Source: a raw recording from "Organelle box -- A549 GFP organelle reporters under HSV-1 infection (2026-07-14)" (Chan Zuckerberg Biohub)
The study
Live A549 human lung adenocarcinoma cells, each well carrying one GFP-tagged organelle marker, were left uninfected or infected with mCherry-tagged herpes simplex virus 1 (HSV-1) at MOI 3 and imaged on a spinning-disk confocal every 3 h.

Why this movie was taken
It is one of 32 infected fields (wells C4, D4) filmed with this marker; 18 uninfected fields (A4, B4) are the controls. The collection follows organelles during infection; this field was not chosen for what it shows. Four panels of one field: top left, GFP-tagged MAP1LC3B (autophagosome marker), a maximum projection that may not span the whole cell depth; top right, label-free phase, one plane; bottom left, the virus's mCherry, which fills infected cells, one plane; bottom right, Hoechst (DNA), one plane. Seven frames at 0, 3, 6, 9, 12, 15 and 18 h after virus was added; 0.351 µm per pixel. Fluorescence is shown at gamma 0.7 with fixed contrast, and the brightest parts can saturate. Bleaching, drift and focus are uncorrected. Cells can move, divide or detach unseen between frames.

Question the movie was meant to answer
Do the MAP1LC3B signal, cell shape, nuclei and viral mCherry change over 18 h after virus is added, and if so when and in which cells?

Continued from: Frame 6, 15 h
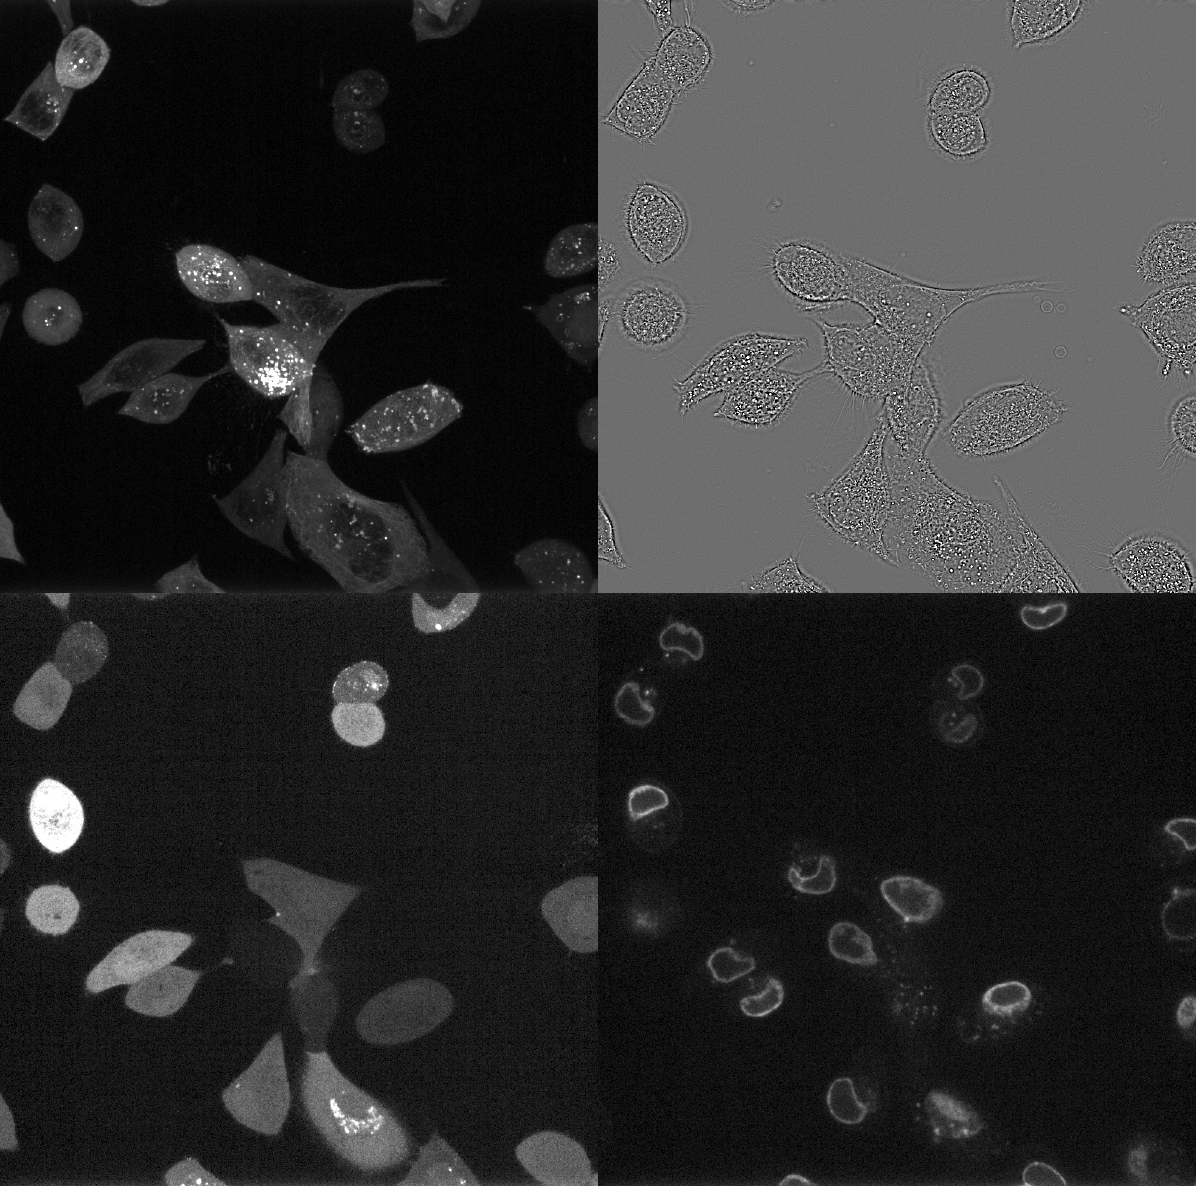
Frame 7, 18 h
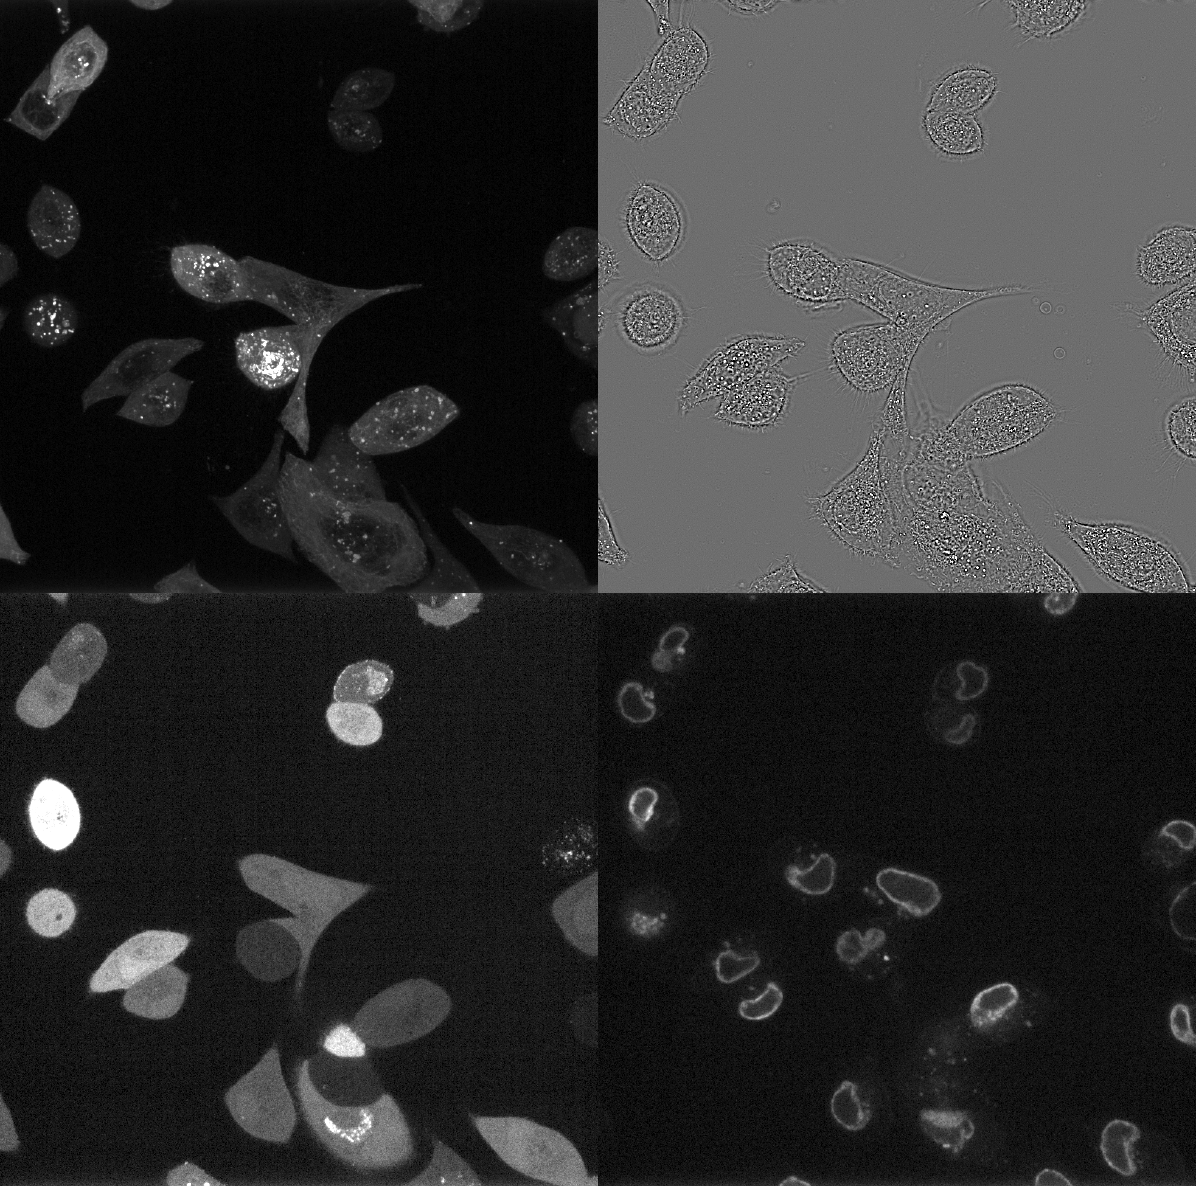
Infection now clearly includes the central cell: its mCherry rises above background, its nucleus becomes lobed, and it rounds up again with LC3B gathered around the nucleus. The bright LC3B cell beside the upper cell still lacks clear mCherry despite its chromatin crescent, so in this cell the reporter misses nuclear signs of infection. A right-edge cell with marginated chromatin likewise shows bright mCherry specks but little diffuse signal.

The round left-hand cell, strongly mCherry-positive for hours, trades diffuse LC3B for many bright puncta: the diffuse signal more than halves while the puncta signal rises about fourfold. The brightest positive cell above it gains some too. Viral restraint is therefore incomplete late in infection; lipidation of the soluble pool, or blocked clearance, could explain the shift, although this cell's nucleus has left the focal plane and a change of depth could add to it.

In the upper cell of the round pair, mCherry remains uneven: a large patch fills the space inside the chromatin rim and signal lines the cell margin, possibly reflecting viral assembly and traffic. The compact, intensely positive body between the oval and pale cells is probably the small bright cell, back in the focal plane and still beside the pale cell as that cell shifted. Even now, the lower-right positive cell elongates into a spindle.

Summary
HSV-1 expresses its genes and replicates its DNA in the nucleus, while the cell's LC3B divides between a soluble pool and autophagosome membranes. At 0 h these A549 cells were mostly spread, mCherry-negative and had mostly diffuse LC3B. By 3 h they had retracted and separated, with only a trace of mCherry in one broad cell. mCherry was clear in a few cells at 6 h, in many by 9 h and in nearly all by 15–18 h. Chromatin gathered into rims and crescents from 6 h, consistent with enlarging replication compartments and often ahead of mCherry. LC3B followed several courses. Puncta built up strongly in some late-expressing cells: the oval cell was most punctate at 9–12 h, and the central cell formed a dense perinuclear cluster at 12 h that loosened and regathered. Many early positive cells kept few puncta, yet one turned strongly punctate at 18 h. Diffuse LC3B meanwhile dimmed in many infected cells, as host shutoff of the reporter would produce. Restraint of autophagy by viral proteins may also act; ICP34.5 does this in some cell types but not in others (PMC9655901). Several infected cells rounded and later re-spread.

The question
All four readouts change, and comparison fields strengthen the answer. Shape changes first (3 h): the cell-covered area falls to about half by 9 h and 48% by 18 h, while it grows to 124–180% of its start in three uninfected fields. Bright-rimmed nuclei and clear mCherry appear at 6 h and become widespread by 9–15 h; such emptied, rimmed nuclei and mCherry were not found in those controls. Attribution to infection is therefore strong for mCherry, chromatin and shape, within the limit that fields of a well are not independent. LC3B changes cell by cell: puncta rise at 6–12 h, most clearly in the oval and central cells with little or no mCherry; they dim in the broad positive cell from 6 h and rise in the strongly positive round left-hand cell at 18 h. Across the field, bright puncta do not multiply, whereas typical diffuse LC3B falls by about 40%. It stays level or rises slightly in the two controls measured, so bleaching is an unlikely cause. Relative to cell area, puncta signal declines in controls but is largely kept here, although rounding packs more cell depth into each projected area and a few uninfected cells are strongly punctate too. LC3B attribution thus remains partial. Timing is resolved only to 3 h, mCherry dates infection poorly, and puncta cannot separate increased formation from blocked clearance.

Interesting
1. The round left-hand cell exchanges diffuse LC3B for puncta between 15 and 18 h, after its puncta had declined from 6 to 15 h, while retaining bright mCherry. Selective loss of the diffuse pool alone would not explain the new puncta. Late lipidation, blocked clearance or aggregation could. The change is large but prominent in only one cell, which also shifted out of the focal plane. A lipidation-defective LC3B (G120A), bafilomycin and an ICP34.5 Beclin-binding mutant would separate these.

2. The bright LC3B cell beside the upper cell has marginated chromatin from 12 to 18 h without clear mCherry, and a right-edge cell with similar chromatin shows mCherry only as late specks. Their infection may be delayed or the reporter weakly expressed; abnormal chromatin from another cause is less likely, since no control nucleus looks like this. I am fairly confident both are infected. Staining ICP4, ICP8 and a late protein would test this.

3. The broad cell accumulates bright mCherry specks from 9 to 18 h in a Hoechst-poor zone within or against its nucleus, apart from LC3B puncta and Hoechst specks. In the upper cell of the round pair, mCherry also lies inside the chromatin rim. Viral assembly in or near the nucleus is therefore a leading possibility, with lysosomal capture or an inclusion above the nucleus still open. The accumulation is clear, its identity uncertain. Capsid and ICP8 staining with optical sections, plus LAMP1, would discriminate.

